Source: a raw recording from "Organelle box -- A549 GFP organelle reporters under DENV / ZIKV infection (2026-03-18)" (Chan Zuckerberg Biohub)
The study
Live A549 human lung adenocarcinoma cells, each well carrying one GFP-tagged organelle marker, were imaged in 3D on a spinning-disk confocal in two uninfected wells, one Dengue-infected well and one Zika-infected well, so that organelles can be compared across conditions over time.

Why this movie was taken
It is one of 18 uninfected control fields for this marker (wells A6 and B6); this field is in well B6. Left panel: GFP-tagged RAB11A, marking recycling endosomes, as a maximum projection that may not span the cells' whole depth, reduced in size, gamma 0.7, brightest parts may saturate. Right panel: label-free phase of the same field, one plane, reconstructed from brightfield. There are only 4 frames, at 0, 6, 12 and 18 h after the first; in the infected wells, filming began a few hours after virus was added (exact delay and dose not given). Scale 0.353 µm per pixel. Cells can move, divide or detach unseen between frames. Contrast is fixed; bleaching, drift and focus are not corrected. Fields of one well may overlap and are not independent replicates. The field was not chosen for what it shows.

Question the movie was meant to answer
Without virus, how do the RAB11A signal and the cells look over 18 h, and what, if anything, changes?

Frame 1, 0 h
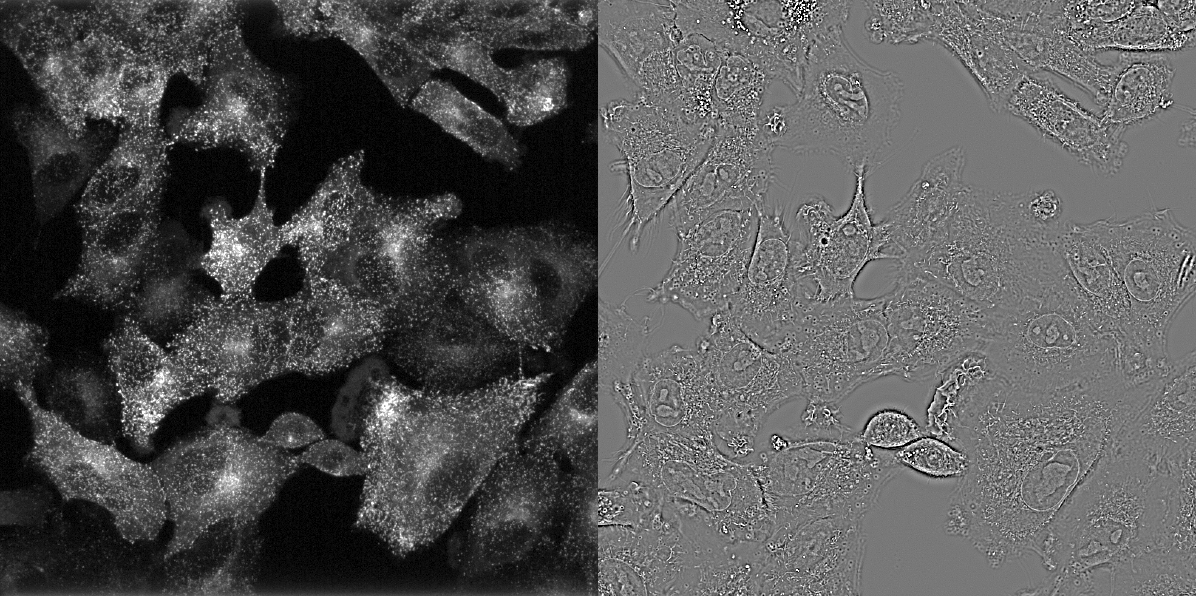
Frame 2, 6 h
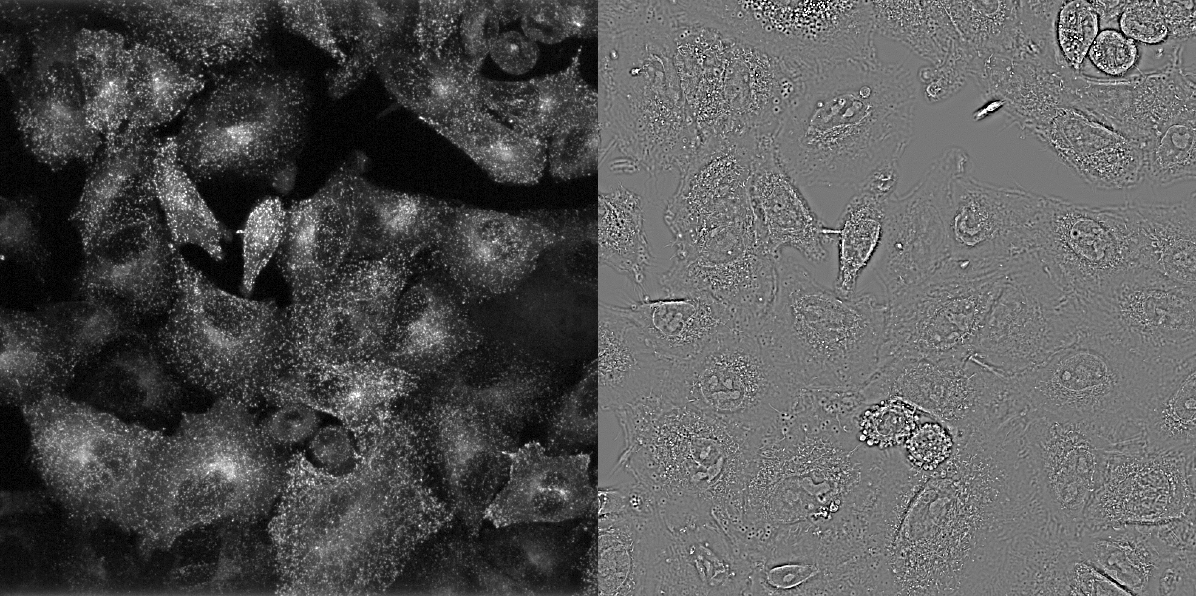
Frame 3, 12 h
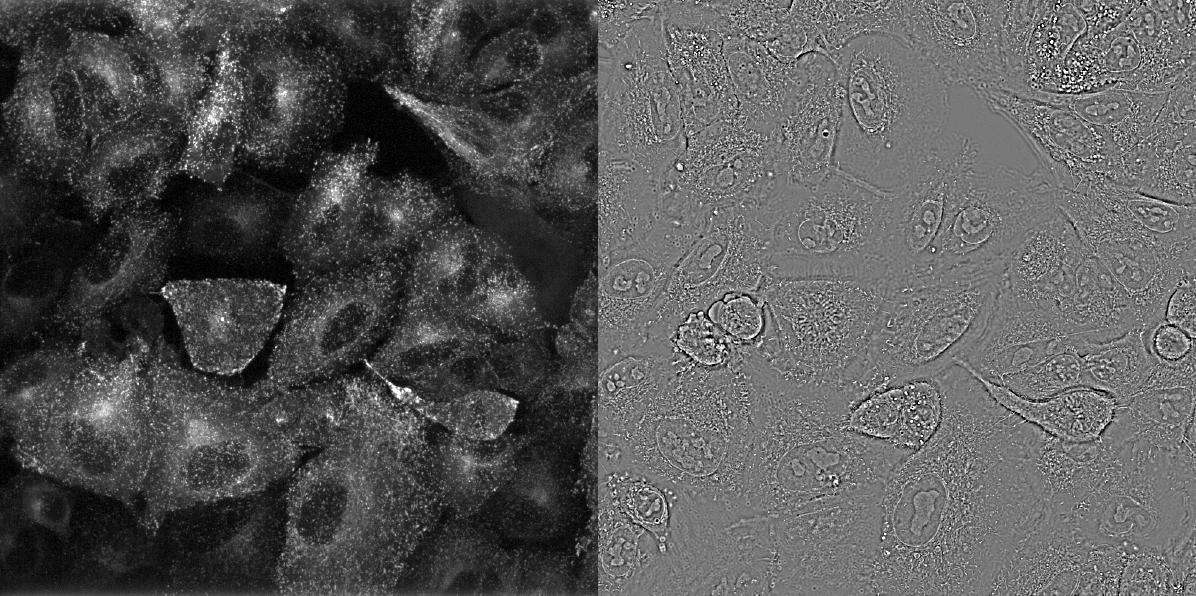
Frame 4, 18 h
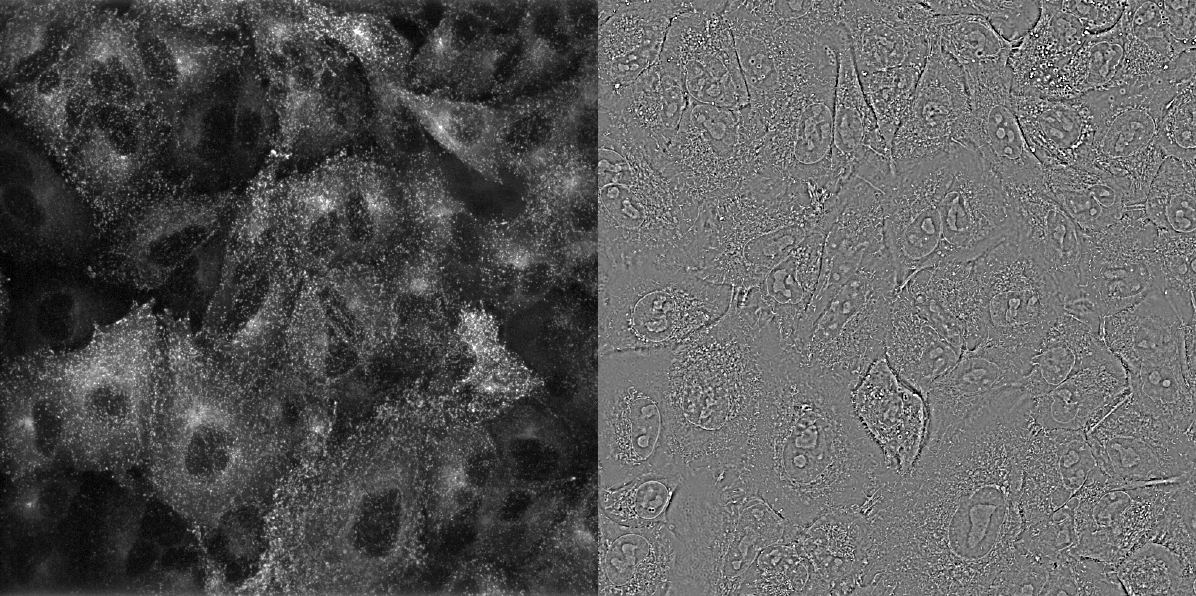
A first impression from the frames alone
A cell without a visible nucleus lines its margin and corners with RAB11A around one central bright spot. Seen: RAB11A puncta form a nearly continuous rim that is brightest at the corners. A single bright spot with a loose cluster lies near the centre. There is no nuclear shadow in the projection, and phase shows a granular disc with no nuclear outline. The edges are straight, dark gaps surround the cell, and a short thread runs from one corner. Most other well-labelled spread cells show a dark nucleus and no such rim. Inference: the cell may be caught in early mitosis, after the nucleus has lost its outline but before rounding, with recycling endosomes split between a centrosomal pool and corner adhesions. A contracted interphase cell is a rival; so is an anucleate fragment, or a nucleus masked by vesicles above or below it. At 6 h a nucleated cell with a concave upper edge sits at about the same place and could be the precursor, but this is unproven.

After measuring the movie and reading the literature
Flat, probably dividing cell edged with RAB11A
The odd wedge-shaped cell is probably starting to divide before it has rounded up, and its recycling-membrane marker lines its margin and corners and forms a bright central spot, but only about half of the similar dividing cells I found had such a bright margin.

What could not be tested comes first. There is no DNA, centrosome, adhesion or volume marker and no z plane, and two texture measures did not single out the rod-filled disc. The mitotic reading rests on appearance and on comparison with other cells.

At 12 h one wedge-shaped cell in this uninfected field stands apart. Its RAB11A margin is about 1.6 times brighter than the zone inside. All 7 edge segments lie at or above the 85th percentile of 1473 others, but only 3 clearly exceed the 95th; corners are brightest. An intense spot lies 0.8 µm from its centroid. The missing nuclear shadow held up: 8 visible nuclei in the same frame darken GFP to 0.24-0.76 of their surroundings, while the target's darkest place is 0.77-0.85. One nucleus comes close, so a masked nucleus is not excluded.

Phase shows neither envelope nor nucleoli, but a disc of short worm-like rods. I read these as chromosomes in prometaphase, with probability 0.8. The best support is an angular cell in another uninfected well, with retraction fibres, bright edge spots in 5 of 5 segments and a band of similar rods matched by a dark GFP strip, which looks like a metaphase plate. A third cell has a rod cluster and bright corners.

The association with mitosis is weaker than it first looks. Of 6 flat or angular cells with chromosome-like rods in 6 movies, 3 have a strong rim, one a single bright corner and two weaker edges. Two of the strong ones were picked for their corners. Interphase and daughter-like cells can be as bright at the edge, and round mitotic cells mostly are not. The maximum projection could itself brighten a thick, steep margin, and could hide a nucleus; membrane-bound GFP is another possibility. Contraction alone may therefore explain the rim.

The central spot fits a pericentrosomal or polar pool, as reported for RAB11, but was not tested. The nearest paper I opened, PMC12852427, already places Rab11-containing structures at the periphery of mitotic NRK cells and recycling compartments at the poles. Reduced recycling in early mitosis is also known. What may be new is only the corner enrichment in flat mitotic A549 cells. The archive's 3D phase and virtual nuclear stain could check chromosomes and thickness; filming every few minutes could show whether the rim forms at mitotic entry.

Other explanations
1. Contracted or retracting interphase cell (0.08). For: top unflagged edge ratios reach 1.2-1.9, and an interphase-looking cell in main frame 2 has bright corners. Against: no nuclear shadow, envelope or nucleoli.
2. Nucleus masked by vesicles above or below, or out of the phase plane (0.10). For: GFP is a maximum projection, phase one plane; one of 8 visible nuclei also had a shallow shadow (0.76). Against: 7 of 8 had deep shadows, and other flat cells show nucleoli in the same plane.
3. Anucleate fragment (0.02). Against: full cell size and a central rod disc.
4. Rods are radially arranged mitochondria (0.10, overlapping 1 and 2). For: size; wide disc; texture scores not special. Against: similar rods form a plate with a GFP void in uninfected1_6.
5. Geometry or plasma-membrane GFP contributes to the rim (0.5, compatible with mitosis). A steep margin holds more vesicles per projected pixel. Against: discrete corner spots in uninfected1_6.
6. Display artefact: unlikely; few saturated pixels, and the rim remains after gamma is inverted.

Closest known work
Nearest: PMC12852427 (opened, passages): structures up to 2 µm containing Annexin A2 with Rab1, Rab11 or transferrin line the periphery of mitotic NRK cells from prometaphase to telophase, while recycling compartments stay at spindle poles. Same: peripheral plus polar pools in mitosis. Differs: fixed rat cells, evenly spaced structures, appearing with rounding; passages read do not describe corners.
PMC4756281 (review, opened): reports Hehnly and Doxsey 2014, RAB11 endosomes on the mitotic spindle and poles. Same: likely central spot. Differs: no rim in passages read.
PMC2198941 (opened): recycling falls from prophase and internalised membrane accumulates in endosomes. No RAB11A map in passages read.
PMC7808676 (opened): FGFR/RAB11 colocalisation shifts by mitotic stage in dividing founder cells, peripheral at anaphase. Different cells and cargo.
PMC6855566 (opened): MYO5B loss and spindle orientation; different question.
PMC10104879 (abstract only): mitotic cells reduce matrix adhesion; no RAB11A in the abstract.
Left as possibly new: RAB11A at the corners of flat, unrounded mitotic A549 cells.

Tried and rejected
Radial-orientation score: not discriminating, dominated by straight edges, not validated on a positive. Rod-scale texture: interphase picks overlap the disc. Thresholds below 0.07 merged the cell with neighbours. Rim as a sign of mitosis only: rejected, since daughter-like, spindle-shaped and interphase edges also reach high ratios, and round mitotic cells are mostly ordinary (ZIKV_6 round cell: 0 of 7 segments above the 95th percentile). Segments were assigned by distance from a cell centre and can include neighbouring edges; unflagged ones include some daughter or rounding cells, so percentiles are approximate. Tracking and volume correction: not possible.

